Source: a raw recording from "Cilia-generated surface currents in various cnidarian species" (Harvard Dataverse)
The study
The archive holds raw videos of live cnidarians from many groups, filmed after fluorescent beads were applied to trace any water movement along the body surface. There are usually three specimens or colonies per species, with no recorded treatments or controls.

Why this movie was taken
It is one recording of that survey, not selected for what it shows, so it may be uneventful. It shows live Nausithoe punctata, a coronate scyphozoan, specimen #1; the life stage (tube-dwelling polyp or medusa) and orientation are not recorded. Beads (63-75 µm) are bright dots, clumps or clouds, or discs when out of focus; glow enlarges them. Cilia are not labelled and no tissue stain is recorded. Single view, colour camera, red fluorescence lighting; the round black border is the edge of the optics. Other objects may be substrate, dish or tools. The excerpt has 300 frames, 0.1668 s apart (one in 5 kept), from 83.0 to 132.9 s of a 152 s video, chosen for a steady view. Bead application time and µm/pixel are unknown. Beads can also move by sinking, leftover flow or the animal's movements, and can stick in mucus; view shifts and focus changes can come from the camera or operator.

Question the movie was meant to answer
Do beads at the animal's surface move, and if so where, in which direction and how, and can ciliary currents be told from other causes?

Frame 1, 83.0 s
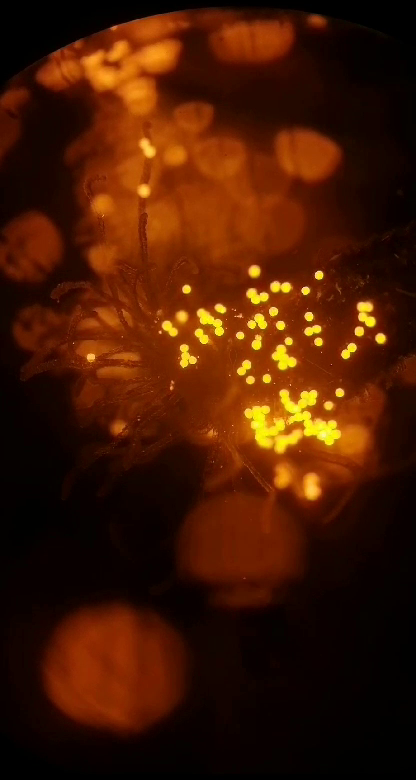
The animal appears to be showing the expanded feeding crown of a Nausithoe polyp: many slender tentacles radiate from a shadowed centre, as in a related Nausithoe polyp with 26-37 thread-like tentacles (PMC7658188). That fits the tube-dwelling stage better than a medusa, although the stage is not recorded. Coronate polyps live in a periderm tube (PMC7658188). In polyps of another scyphozoan, Aurelia, the outer tentacle cells bear stinging capsules, contain lengthwise muscle fibres and carry cilia (PMC4524682). Muscle bends tentacles toward the mouth, while coordinated cilia can carry water, mucus and particles along a surface for feeding or cleaning.

The beads test whether that happens here. Ciliary transport should give steady, repeatable paths along the tissue even when the body is still. Muscle would carry tissue and beads together, sinking would follow gravity, and mucus would hold beads in place or move them as a clump.

The crown is now open, with most tentacles spread and one long tentacle extended with beads along it, probably stuck. Most sharp beads lie beside the shadowed centre rather than on it, over a debris-flecked surface that may be tube or substrate, and they crowd into a dense patch at one side. Only a few clusters lie close to the tentacle bases, so many beads may not be testing living tissue at all. The large, dim discs are probably beads far out of focus. One frame cannot show whether any cilia are driving flow.

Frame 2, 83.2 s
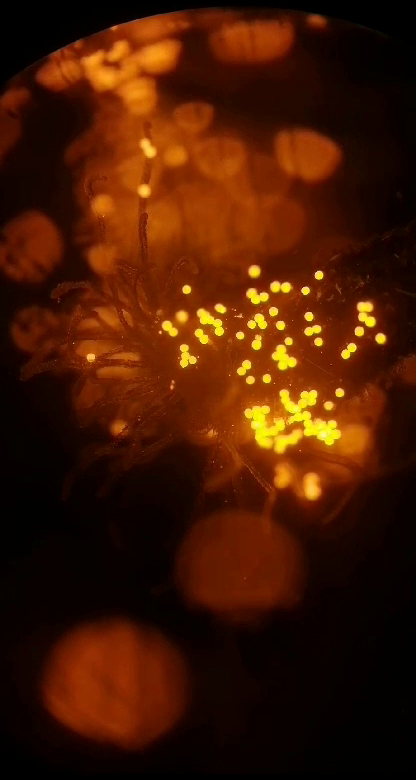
The polyp holds its crown still over this interval: tentacles keep their curvature and spacing, and the sharp beads beside the centre and in the dense patch stay in place. No muscle contraction or surface transport is detectable here, although 0.17 s is too short to exclude slow ciliary creep. Beads held by mucus or simply resting on a surface would both look like this.

The water around the outer crown is not still, or its beads are sinking. Two large, defocused beads, one overlapping the outermost tentacle tips and one farther out, shift together, away from the animal, by roughly two in-focus bead widths, while the crown stays fixed, so a camera shift does not explain it. Their blur places them well outside the plane of the sharp beads, probably too far from the tissue for cilia to be the obvious driver. Sinking or leftover flow is more likely, but the direction of gravity is unknown.

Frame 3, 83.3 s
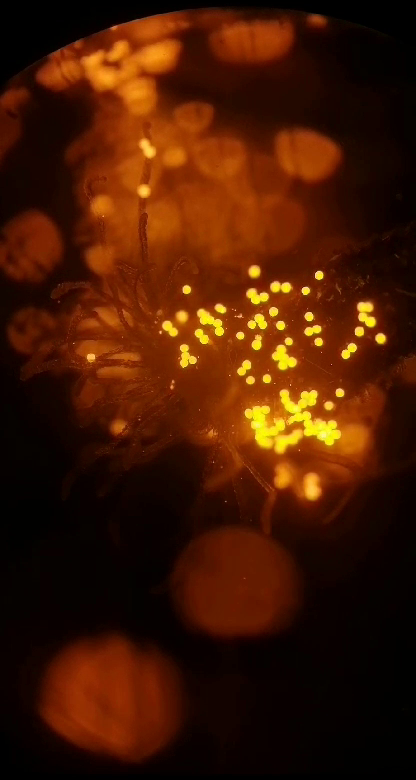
The polyp keeps its crown open and still: the tentacles hold their curves, the beaded tentacle stays extended, and the sharp beads beside the centre and in the dense patch keep their positions relative to one another. Neither muscle bending nor ciliary transport is detectable at the surface. Those beads could be lodged in mucus or simply resting, and slow creep is still possible.

Around and beyond the outer tentacle tips, the two defocused beads keep travelling away from the animal in nearly the same direction, by about two sharp-bead widths each. Persistence over a second interval makes a brief jolt less likely and fits steady sinking or a slow background flow. Fine specks in focus near these tips stay put, so the motion is not a view shift; they may be attached, so they don't prove the nearby water is still. Nothing yet ties the drift to cilia.

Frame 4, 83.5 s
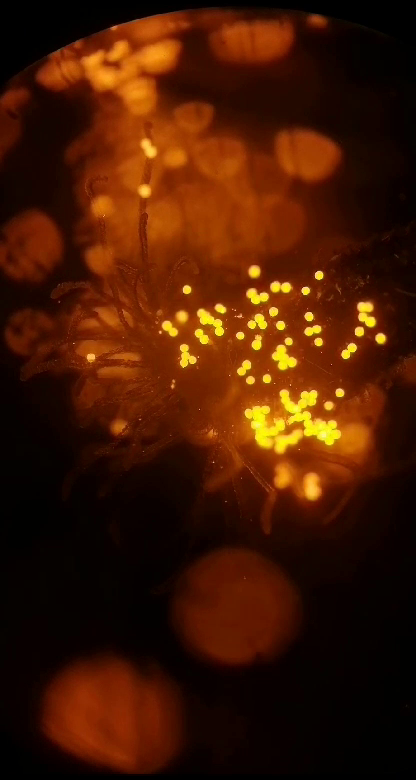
The polyp still holds its crown open without a visible contraction. Its tentacles keep their curves, and the sharp beads beside the centre, in the dense patch and on the extended tentacle do not change position, so any surface transport remains below detection. Tissue that looks this still gives no sign of muscle pumping water.

Around and beyond the outer tentacle tips, the two defocused beads continue away from the animal, the nearer by about three sharp-bead widths and the farther one by about two and a half. Using bead size as a rough scale, that is on the order of 1 mm/s for both. Stokes settling of slightly dense beads this size would probably be slower, so I now lean toward background flow, perhaps added to sinking, although the bead density is unknown. The small difference in speed is within the uncertainty of their soft edges. A ciliary current reaching that far cannot be excluded, but no bead at the surface supports it.

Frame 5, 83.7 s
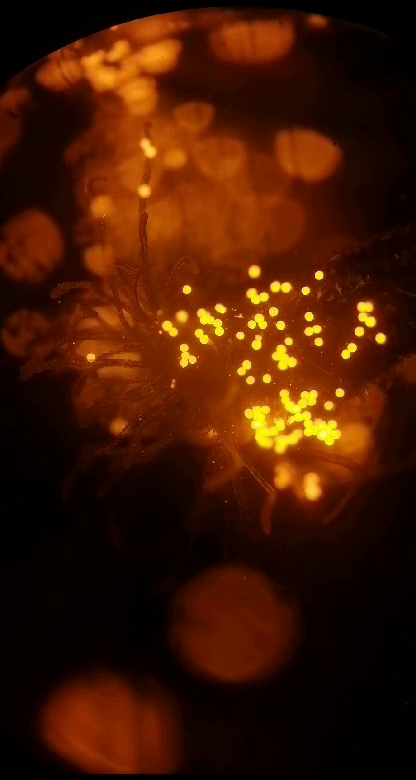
The polyp keeps its crown open and motionless, with no tentacle bending and no displacement of the beads beside its centre, in the dense patch or on the extended tentacle. After about 0.7 s of stillness, any ciliary transport of those beads must be slow, absent or blocked, for instance by mucus holding them. Beads resting on tube or substrate would stay still whatever the cilia do.

The two defocused beads keep moving away from the crown by about two sharp-bead widths each. That is somewhat under 1 mm/s, with no clear acceleration or slowing given their blurred edges, so continued flow, perhaps with sinking, remains the likely cause.

A faint tentacle reaches close to the nearer bead in projection. That tentacle and a nearby fine speck stay put as the bead's image passes, so the bead is probably at another depth, with no sign that the tentacle is pushing it.

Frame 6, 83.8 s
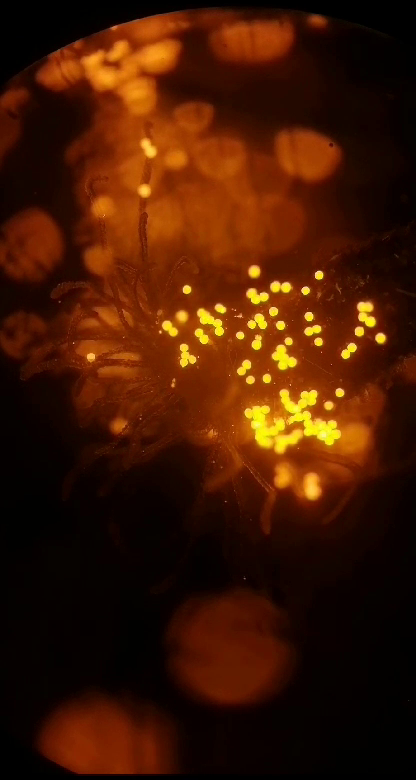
The polyp still holds its crown open, with no sign of contraction or surface transport: its tentacles keep their curves, and the sharp beads beside the centre and in the dense patch keep their spacing.

Both defocused beads continue away from the crown, now by nearly three sharp-bead widths each, or on the order of 1 mm/s. That is a little faster than in the last interval, but their soft edges make it uncertain whether they truly accelerated. Their similar speeds favour a shared current, perhaps with sinking, over a push from the animal.

The nearer bead's image has now cleared the fine speck it overlapped, and the speck and the faint tentacle beside it have not moved. This supports a depth difference. The tentacle does not visibly bend in the drift, so it is either outside the moving water or stiff enough to resist it.

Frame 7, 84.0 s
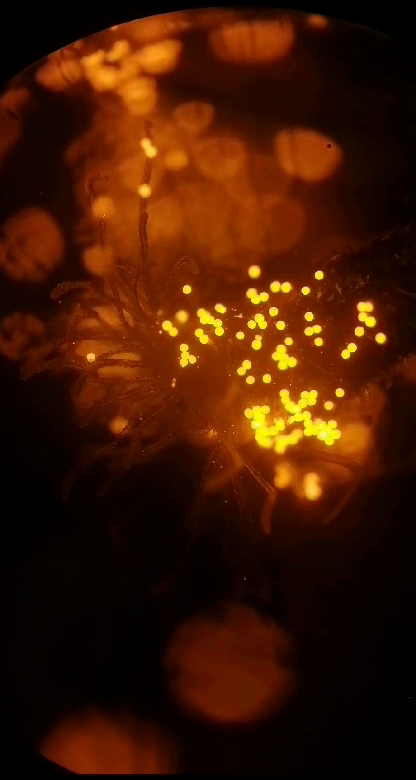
The polyp keeps its crown open and quiet: its tentacles do not bend, and the sharp beads beside the centre, in the dense patch and on the extended tentacle stay in place. After about one second, surface transport is still undetectable, though this does not show that cilia are absent or idle, because mucus could be holding the beads.

The two defocused beads, or perhaps small clumps, move on from the crown by about two sharp-bead widths each, so the hint of acceleration in the last interval was brief or a measurement error. The nearer one's blur disc keeps nearly the same size, so it is travelling mainly across the view. If the camera looks straight down, that favours flow over sinking, but the viewing direction is unknown. Defocused beads elsewhere around the crown do not share this drift. The largest discs stay put, and several smaller ones near the extended tentacle have crept only about half a bead width since 83.0 s, so they are probably in much quieter water, resting on something or sinking slowly.

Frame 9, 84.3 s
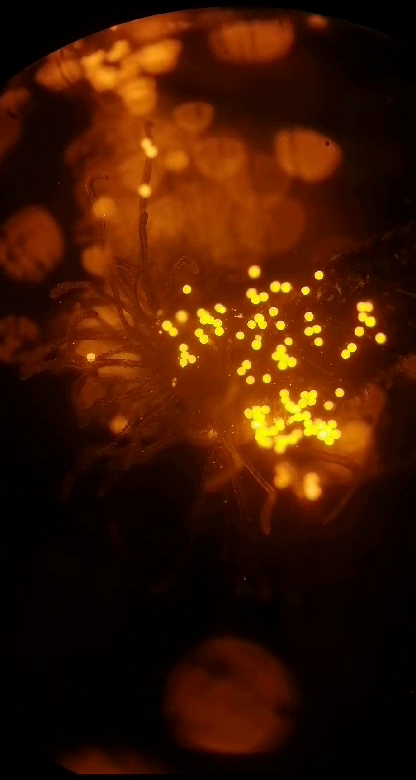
The polyp stays expanded and quiet: its tentacles do not bend, and the beads beside the centre, in the dense patch and on the extended tentacle hold their spacing. After about 1.3 s, the tissue still shows no muscle contraction and no detectable ciliary transport.

The nearer defocused bead or clump moves another three to four sharp-bead widths away from the crown over 0.33 s, in two similar steps, at roughly 0.8 mm/s. The farther one keeps pace as it leaves the view. Such steady, shared motion resembles sustained drift more than a push from the animal, but flow and sinking remain inseparable.

Dark patches within the nearer disc change position as it travels. A tentacle or other object may be blocking part of its light, but whether the bead lies in front of the crown or behind it cannot be told from this, so its motion says little about currents at the polyp's own surface.

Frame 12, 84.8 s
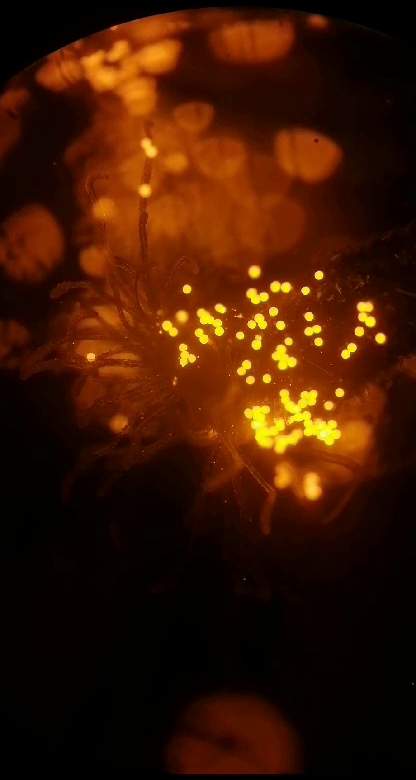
The polyp stays expanded and quiet: its tentacles do not bend, and nearly all sharp beads beside the centre, in the dense patch and on the extended tentacle hold position. One small cluster near the tentacle bases may have shifted by about a seventh of a bead width since 83.0 s (near 5 µm/s), which is too little to assign to cilia, mucus or tissue.

The water around the crown seems to hold more than one drift. The large defocused bead or clump continues away by about seven sharp-bead widths, near 0.9 mm/s, speeding up with each step. Yet a small dark particle on the opposite side of the crown creeps sideways by about one bead width, and a faint speck well outside the crown moves slightly the opposite way from the bead. A single uniform current does not fit; sinking of the bead or circulation that changes with depth is likelier, and neither requires cilia. The bead's uneven pace fits flow better than simple steady sinking.

The dark patch in the bead's disc advances faster than the disc itself, so it is not simply the shadow of a fixed tentacle in focus, and the bead's depth relative to the crown stays unknown.

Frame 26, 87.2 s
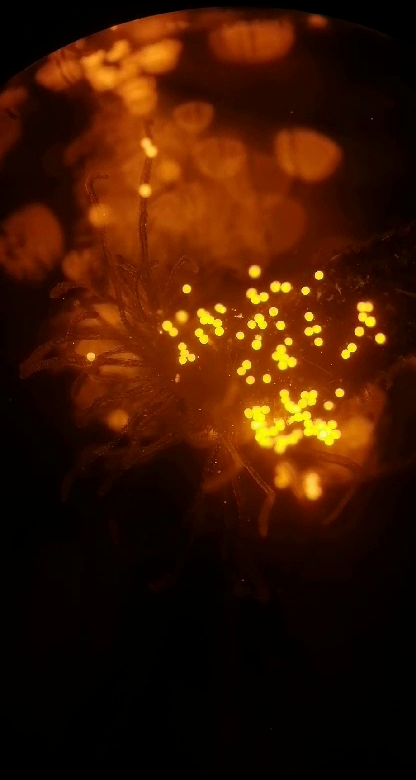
The polyp keeps its crown open and at rest, and no tentacle bends. Most sharp beads beside the centre, in the dense patch and on the extended tentacle keep their arrangement, so they are probably lodged in mucus or resting where any flow is too weak to shift them. The exception is one small cluster near the tentacle bases: it has crept about a third of a bead width since 83.0 s, near 5-6 µm/s, away from the shadowed centre. A small pale particle beside the centre moves about half a bead width in this interval as well. Sliding mucus, slow tissue movement or a local ciliary current could each do this.

The surrounding water shows faster movement with a shared sideways component. The dark particle crosses about four bead widths in 1.5 s (very roughly 0.2 mm/s), and several soft-focus beads among the tentacle images creep the same general way by one or two bead widths. The fast bead leaves the view separately. Weak circulation fits this best; cilia remain possible, but no in-focus bead follows a longer path along tissue.

The clump among the tentacles changes outline as it creeps, perhaps because tentacles partly hide it.

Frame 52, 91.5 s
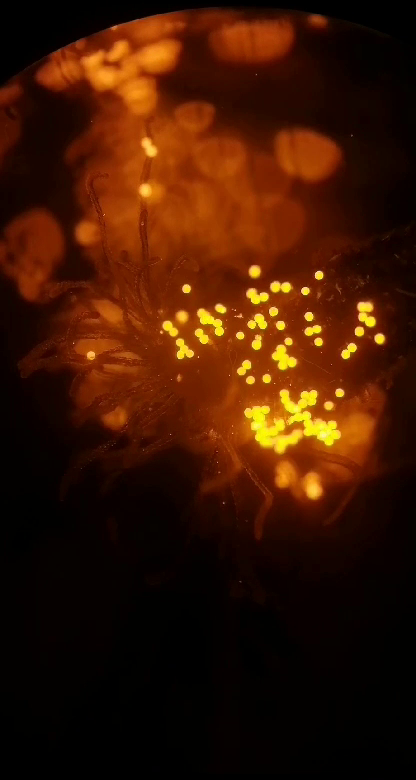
The polyp stays expanded, with no clear tentacle contraction, while the water around its crown keeps circulating slowly. Two soft-focus beads near the extended tentacle each drift about two and a half bead widths on parallel slanting paths, and a clump among the neighbouring tentacles goes about six, roughly 0.1 mm/s, in the same general direction. The steady pace without tentacle strokes argues against muscle, but residual flow, sinking or a weak ciliary current could all do this. The clump loses its scalloped outline as it clears the tentacles, which supports their having partly hidden it.

The extended tentacle's beads stay put as one drifting disc overlaps them, as expected if they are stuck.

The small cluster near the tentacle bases creeps on and a little faster: it shifts about 0.6 bead width, roughly 10 µm/s, away from the shadowed centre, while adjacent beads hold still. The cluster keeps its shape as it goes, so mucus may be dragging it as a raft. Local tissue movement or ciliary transport could also explain this.

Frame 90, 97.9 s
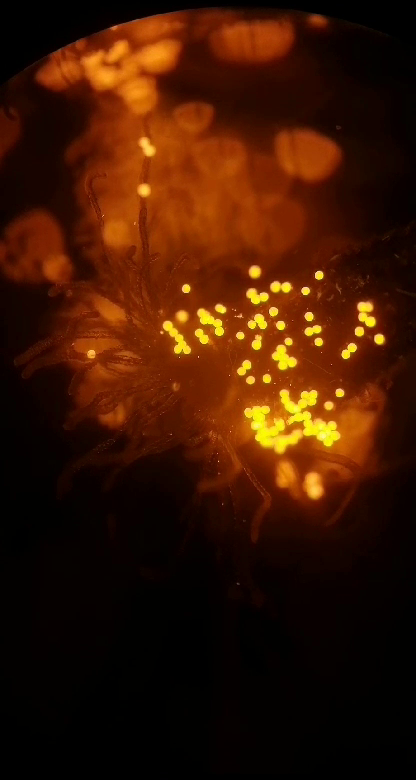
The polyp's crown stays open while water or sinking beads keep drifting past it. The two soft-focus beads near the extended tentacle travel about five and six to seven sharp-bead widths along nearly parallel slanting paths, roughly 60-70 µm/s, and the clump leaves the view. One bead's image crosses the beaded tentacle without being caught or slowing clearly, so it is probably at another depth. A broad drift, rather than transport along that tentacle, remains the likelier reading.

The small cluster near the shadowed centre keeps creeping: it moves another 0.5-0.6 bead width, at about 5-7 µm/s, away from the centre and toward neighbouring beads that hold still. The small pale particle nearby moves about one bead width in a different direction, reversing its earlier course. Divergent motion and a reversal suggest flexing tissue or shifting mucus more than a shared ciliary stream, though a local ciliary current is still possible. Some outer tentacle tips also seem to shift slightly, so weak muscle activity may contribute.

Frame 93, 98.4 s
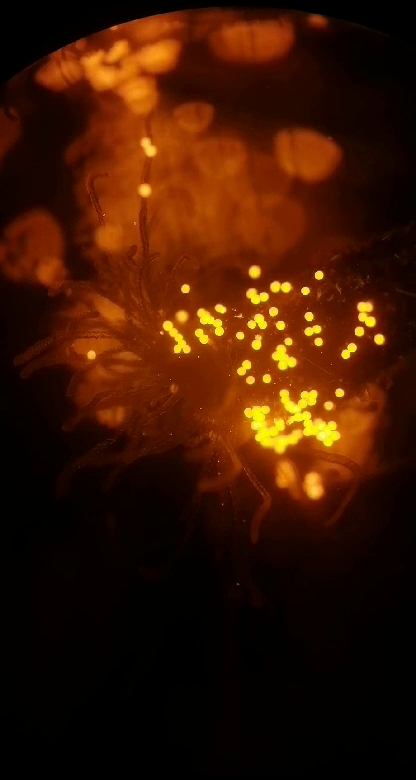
The polyp now shows slight muscle activity in its tentacles while the crown stays open. Short tips beside the base of the extended tentacle shift outward by a fraction of a bead width, and a gap between neighbouring tentacles widens progressively over 0.5 s. This is probably local epithelial muscle bending rather than coordinated feeding, and it strengthens the earlier hint of tip motion.

The two soft-focus beads each drift a little under one bead width, at roughly 0.1 mm/s, along the same slanting course. Their matched motion, without a stroke of the whole crown, still favours shared flow or sinking.

The small pale particle near the shadowed centre moves about a third of a bead width in almost the same direction, but more slowly. It may ride slower water near the tissue or be tugged by moving tentacles; a ciliary current would look similar. The sharp beads nearby and on the extended tentacle hold position, so no general surface transport is evident.

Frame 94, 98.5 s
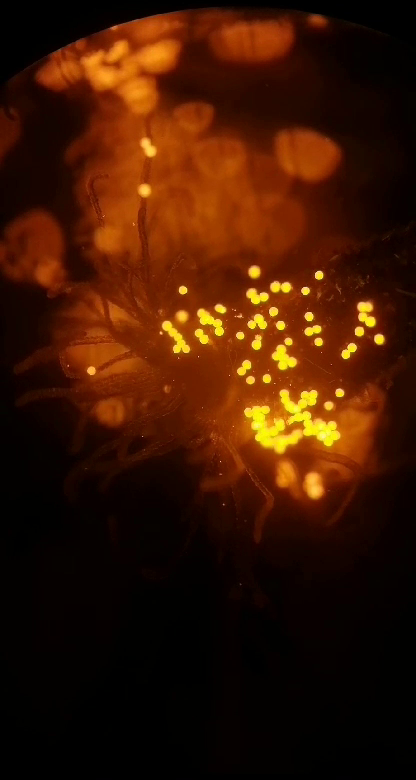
The polyp makes a fast movement: a whole sector of its crown, opposite the dense bead patch, swings in one sense around the mouth region, away from the extended tentacle. Several tentacle tips there shift by one to three bead widths in 0.17 s, and the tentacles part enough to uncover a defocused bead image. This is probably epithelial muscle contracting, perhaps coordinated by the nerve net; a sudden water jolt is less likely, since the dense patch and most defocused beads barely move.

The lone bead among these tentacles shifts nearly two bead widths with them, roughly 0.8 mm/s, so it is probably stuck to one or pulled along. A sharp bead near the extended tentacle's base is flicked about a third of a bead width, and clusters beside the tentacle bases, including the creeping one, twitch by about a tenth. Beads farther along the debris-flecked surface do not move. Only the beads near the crown therefore seem coupled to living tissue.

The pale particle near the centre jumps outward about two-thirds of a bead width, far faster than before, supporting tissue tugging over steady ciliary transport. The earlier "local bending" now looks like the possible onset of this broader movement. It ends the rest period, and bead motion here no longer isolates cilia.

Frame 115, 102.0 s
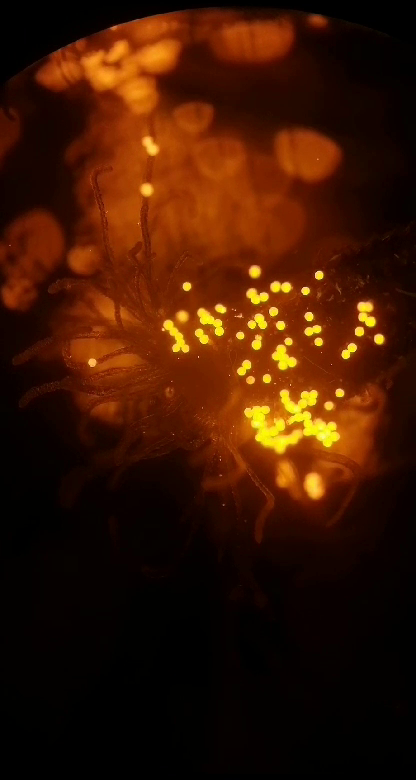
The polyp's swing ends and largely reverses. One tentacle in the moving sector travels about two and a half bead widths farther by 99.0 s, then returns most of that distance, slowing as it goes. Its neighbours and the lone bead also move back toward the extended tentacle, the bead by about one width, roughly half of what it had been displaced. Relaxing epithelial muscle and elastic recoil would explain this. In Aurelia polyps the tentacles are solid, with lengthwise muscle outside a core of large vacuolated cells (PMC4524682), and such a core probably helps them spring back. Active bending the other way is also possible.

The sharp bead flicked near the base of the extended tentacle now moves back and slightly past its former place, about 0.6 bead width at a mean of 12 µm/s, slowing as the tentacles do. The beads on that tentacle shift slightly, so recoiling tissue almost certainly carries it. Neighbouring clusters barely move.

The two soft-focus beads continue steadily at about 80-90 µm/s through swing and recovery. This makes tentacle strokes an unlikely driver and leaves flow or sinking.

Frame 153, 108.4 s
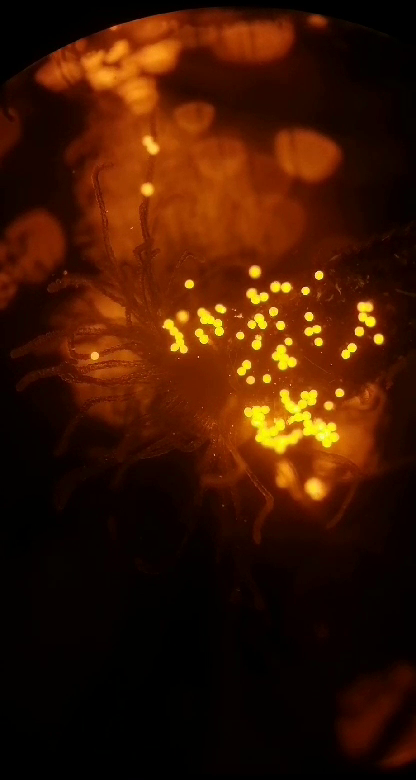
The polyp's muscular recovery slows to a gentle creep with its crown still open. Two tentacles in the sector that swung keep easing toward the extended tentacle, and the lone bead follows by only about 0.8 bead width in 6.4 s, near 8 µm/s. The sharp bead by the extended tentacle's base slows to about 4 µm/s, so both probably ride recovering tissue. Most other sharp beads stay put.

The water shows opposing motion. A faint speck beyond the tentacles advances toward the crown by about 11 bead widths, roughly 0.15 mm/s, while a large defocused object enters nearby and moves away at about 1 mm/s. Sinking alone cannot explain both, so circulation at different depths is likely; a ciliary contribution is possible but not shown.

The pale particle near the centre moves outward about one bead width, near 15 µm/s, then fades from view. Its course resembles the remaining soft-focus bead's steady 0.1 mm/s drift and differs from the tentacles', weakening my earlier preference for tissue tugging in favour of slow near-surface flow, at least now.

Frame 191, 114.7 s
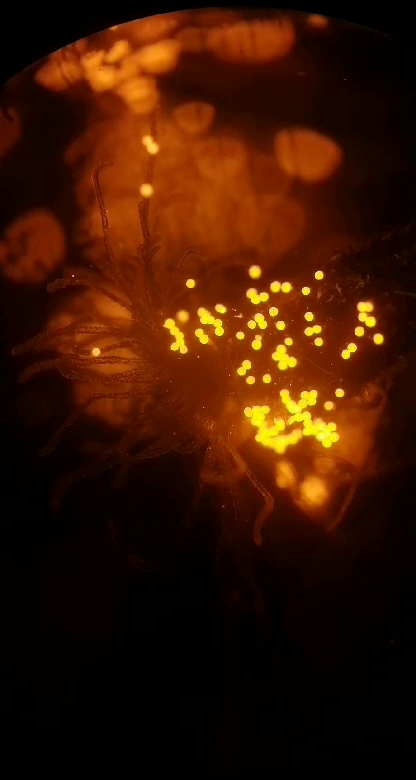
The polyp keeps recovering, and tentacles in the sector that swung now spread outward again. The faint tips farthest from the extended tentacle end up about two bead widths farther out over 6 s, without an abrupt stroke. Relaxing muscle and elastic tissue probably restore this feeding posture, though active bending is possible. The lone bead creeps by about half a bead width (near 6 µm/s) and the bead by the extended tentacle's base by much less, so both are settling as expected for beads carried by tissue.

The large object leaves view within a second, while a small faint disc beyond the crown moves about three bead widths obliquely toward it, then fades from view by about 110 s. Near 113-115 s another faint disc emerges from behind the swung tentacles and drifts outward at roughly 0.2 mm/s. This supports layered circulation. One soft bright bead by the dense patch shifts slightly and blurs as its sharp neighbours stay put, so it has probably moved in depth, by sinking, flow or tissue motion. Most sharp beads still hold, giving no evidence of ciliary transport.

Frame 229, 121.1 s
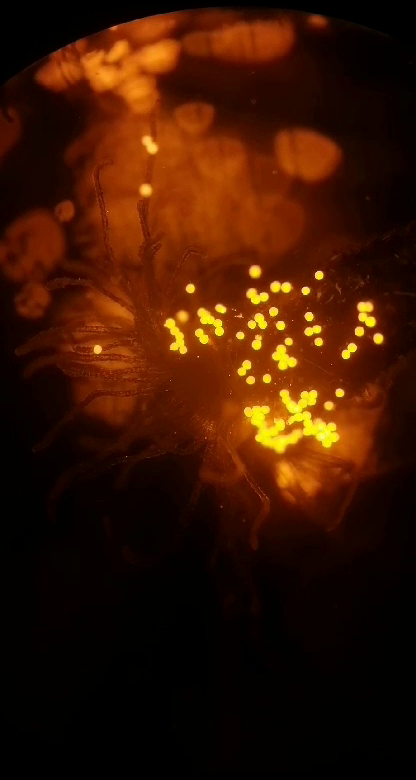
The polyp keeps its crown open as tentacles adjust gently: several tips opposite the dense patch's upper neighbours extend by about a bead width, while one near the lone bead draws in slightly. The lone bead creeps about a third of a bead width inward, near 4 µm/s, so it probably rides a tentacle.

The bead by the extended tentacle's base behaves differently. It holds still until about 119 s, then moves some 0.6 bead width toward the centre in 2 s, near 20 µm/s, while neighbouring clusters stay fixed. This late start suggests tissue bending or mucus slipping more than steady ciliary transport, though a local current is possible. My earlier reading that it was settling was premature.

Two defocused discs emerge beside the crown and drift outward in parallel at very roughly 45-50 µm/s, which fits shared flow. One sharpens while the soft beads by the dense patch blur further into a glow crossed by tentacle shadows. Beads are therefore also changing depth, by sinking or circulation, with ciliary driving still unshown.

